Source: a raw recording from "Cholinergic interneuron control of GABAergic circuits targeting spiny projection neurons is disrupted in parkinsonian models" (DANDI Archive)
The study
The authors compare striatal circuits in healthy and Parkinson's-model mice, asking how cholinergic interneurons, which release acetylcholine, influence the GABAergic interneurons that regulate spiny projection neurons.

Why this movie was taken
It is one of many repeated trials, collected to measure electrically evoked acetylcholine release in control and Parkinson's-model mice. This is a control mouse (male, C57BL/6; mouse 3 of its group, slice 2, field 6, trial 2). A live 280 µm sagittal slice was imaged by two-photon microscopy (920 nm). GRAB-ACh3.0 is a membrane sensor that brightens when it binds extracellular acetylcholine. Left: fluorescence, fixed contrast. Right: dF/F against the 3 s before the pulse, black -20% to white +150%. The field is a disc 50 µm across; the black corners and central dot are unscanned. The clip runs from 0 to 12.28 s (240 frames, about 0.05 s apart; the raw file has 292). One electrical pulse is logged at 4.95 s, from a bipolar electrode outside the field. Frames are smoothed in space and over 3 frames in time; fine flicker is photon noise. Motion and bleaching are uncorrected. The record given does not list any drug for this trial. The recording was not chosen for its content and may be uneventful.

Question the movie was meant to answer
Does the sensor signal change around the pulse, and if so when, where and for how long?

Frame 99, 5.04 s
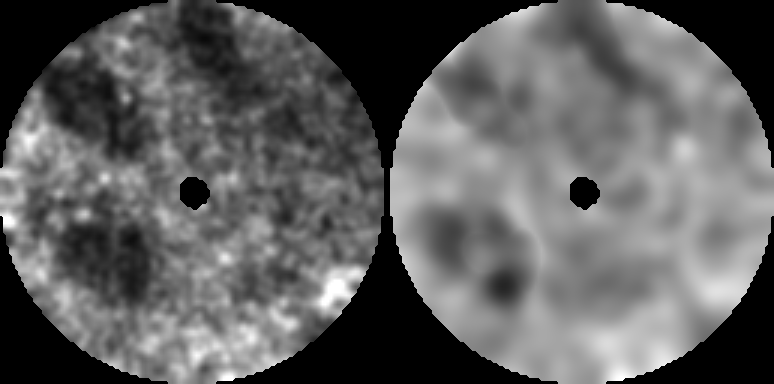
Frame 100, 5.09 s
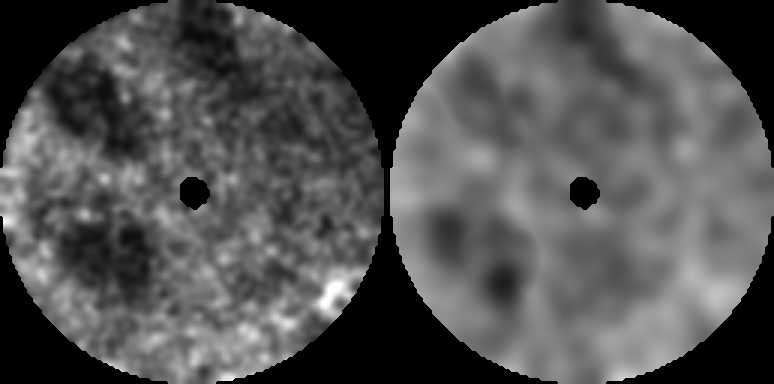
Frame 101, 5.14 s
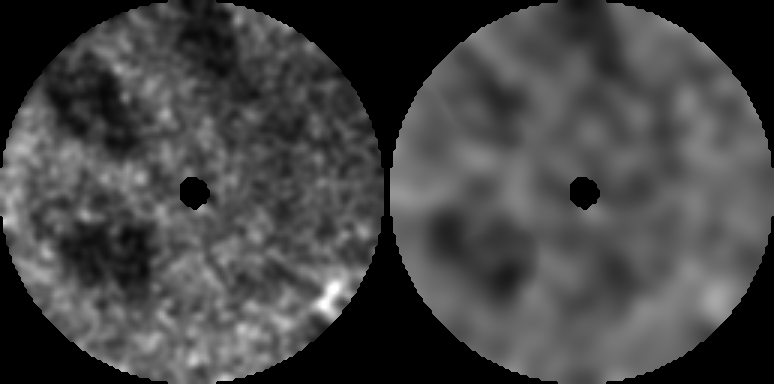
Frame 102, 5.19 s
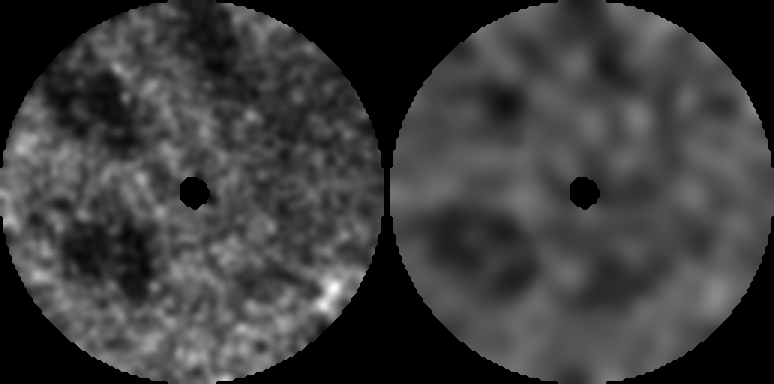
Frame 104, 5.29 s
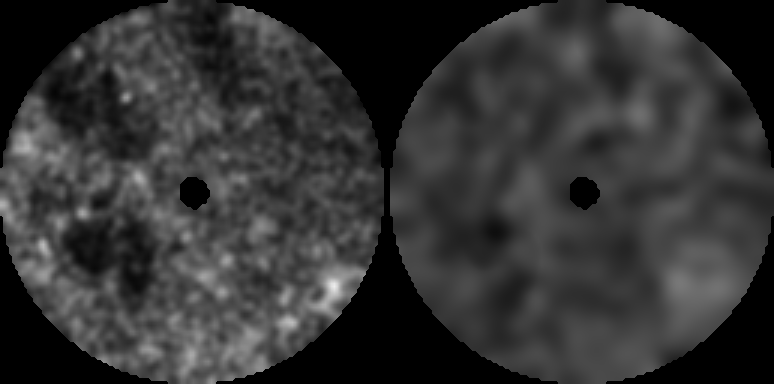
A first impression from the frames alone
A marginal microdomain keeps its acetylcholine signal longer, and its late excess broadens inward. Seen: this site has the strongest crest (about 130% dF/F). At 5.24-5.29 s the excess is no longer a compact spot but a patch several micrometres wide, with a second lobe nearer the field centre. It shrinks back to the margin by 5.45 s and is near the general level by 5.60 s. A second strong focus at another part of the margin, also high at 4.98-5.04 s, fades with its surroundings, so a high crest does not by itself produce the tail here. Inference: locally slower removal of acetylcholine (less acetylcholinesterase or restricted diffusion), brief asynchronous release, or sensor near saturation. The broadening could be diffusion or noise in two or three frames that share smoothed data.

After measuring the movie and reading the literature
One small patch keeps its acetylcholine glow longer
In one trial, after one electrical pulse, the acetylcholine signal in one patch of striatum several micrometres wide stayed above what its own peak would predict until about 0.6 seconds after the pulse; without a repeat trial we cannot say whether that place is special or why.

Two limits come first. This is one site in one trial, with no repeat of the field to open, and no test here identifies a cause.

One electrical pulse floods this striatal field with acetylcholine, and the sensor signal falls back with a time constant of about 0.2 s. The first reader noticed one bright place near the edge that lets go more slowly. In this trial it does.

The field is scanned in a spiral and the margin lags the centre, so I compared the site only with tissue at the same radius. It keeps 44% of its peak in the late window, against 27% around the ring; time constants are 0.28 and 0.19 s. After scaling for peak and removing drift, the excess is 0.138, largest at 5.24-5.40 s and gone by about 5.55 s; two interleaved halves of the patch agree. Of 152 overlapping places, 3 pass a z of 3.5, the strongest here, and no window without a pulse matches it. Small tissue shifts cannot produce it.

Several results count against a strong reading. One ring place reaches 0.127 without noise weighting. If the scale is left free, the ring's own time course fits acceptably and a slower shape improves it by 10.5 chi-square units, borderline once the search over places is counted. This is not the strongest crest: the other focus peaks higher (1.32 against 1.14) and fades fast, which also argues against saturation alone. The inward broadening is marginal (p=0.034, unplanned), and the inner lobe was raised near the crest.

Cause is open. Free acetylcholine should spread 13-19 um in 0.3 s on assumed constants, so a stationary patch hints at continued local release or a sensor property. But a delayed bump and plain slower decay fit equally well (AIC 16.3 and 17.2), and the brightest membrane in the patch has a higher late signal.

Under the same strict test 1 of 5 other movies shows a comparable patch; a looser test flagged all five, so it was too generous or patchy decay is common.

The source paper, in the passages read, reports trial-averaged traces and amplitudes, not maps within a field. The nearest known result I opened used this sensor in retina: hot spots with a space constant of 0.87 um and a decay of 141 ms. Striatal microdomains are known at about 50 um in behaving mice, and esterase inhibition lengthens decay in striatal slices. What is left as new is a single slow patch seen once: a new case of a known kind at most. The decisive check is the other trials of this field, unsmoothed.

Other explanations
Slower removal (less acetylcholinesterase or restricted diffusion), about 20%. For: tau 0.28 vs 0.19 s; slower decay fits as well as a bump. Against: free diffusion should erase a small patch, and the model in PMC8878708 predicts no effect of blocking esterase at 5 um over a few hundred ms. A barrier-enclosed pocket is not excluded.
Sensor effect (slower unbinding, saturation, membrane composition), about 20%. For: baseline is 1.5 times the ring and the brightest pixel quartile has the highest late dF/F (0.43 vs 0.30-0.35). Against: the second focus peaks higher (1.32) with similar brightness yet fades fast, so saturation alone fails.
Noise and selection, about 20%. For: the site was picked by eye for its tail; freeing the scale leaves only borderline evidence; other ring places reach 0.127. Against: no no-pulse window matches it, and pixel halves agree, though pixel halves share smoothing.
Motion, focus or scan timing, about 5%. In-plane motion and timing were tested and fail; axial motion is untested.

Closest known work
Nearest: PMC7925691 (opened at passages): the same sensor (ACh3.0), two-photon, retina; single starburst stimulation gives local transients with space constant 0.87 um and decay 141 ms. Same: micrometre-scale local acetylcholine signals. Different: tissue, sparse cell-specific expression, averaged trials. Left as new: only that one striatal patch had a longer tail than its surroundings after a field-wide pulse, in one trial.
PMC8878708 (opened at passages): review and model of striatal acetylcholine in space and time; cites a length constant near 1 um from others and says no extensive striatal study existed. Different: a model.
PMC12711930 (opened at passages): heterogeneous striatal acetylcholine microdomains in behaving mice. Different: about 50 um tiles, in vivo, another sensor (iAChSnFR).
PMC13449880 (opened at passages): GRAB-ACh3.0 in striatal slices; esterase inhibition prolongs decay. Different: no local differences within a field in the passages read.
PMC7850973 (not opened): micro- and nanoscopic mapping with such sensors.

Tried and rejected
Scan-time artefact: the margin lags the centre in the first response frame, so comparisons use rings of equal radius. Motion: apparent shift is at most about 1 display px (0.13 um); 1-2 px shifts change this site by no more than 0.016. White-clipping: at most 0.2% of pixels. Slow drift: real, -0.044 early to +0.033 late; removing it lowers the excess from 0.152 to 0.138. Saturation as sole cause: contradicted by the second focus. Diffusive inward spread: marginal. Uniqueness by ratio alone: rejected, since other places on such rings reach 0.50-0.56. Sensitivity: a 0.14 injected excess passes the ring maximum at only 70% of places. A first run of the model comparison failed with an error and was replaced.
Processing: 1-2-1 frame smoothing and spatial smoothing join neighbouring frames and pixels, and could make a short noise blip look like a 3-frame patch or a spreading one; they cannot by themselves favour one place over five frames. Baseline division was rechecked with peak scaling. The excerpt drops only frame 1 and the end. The unsmoothed raw file was not available.

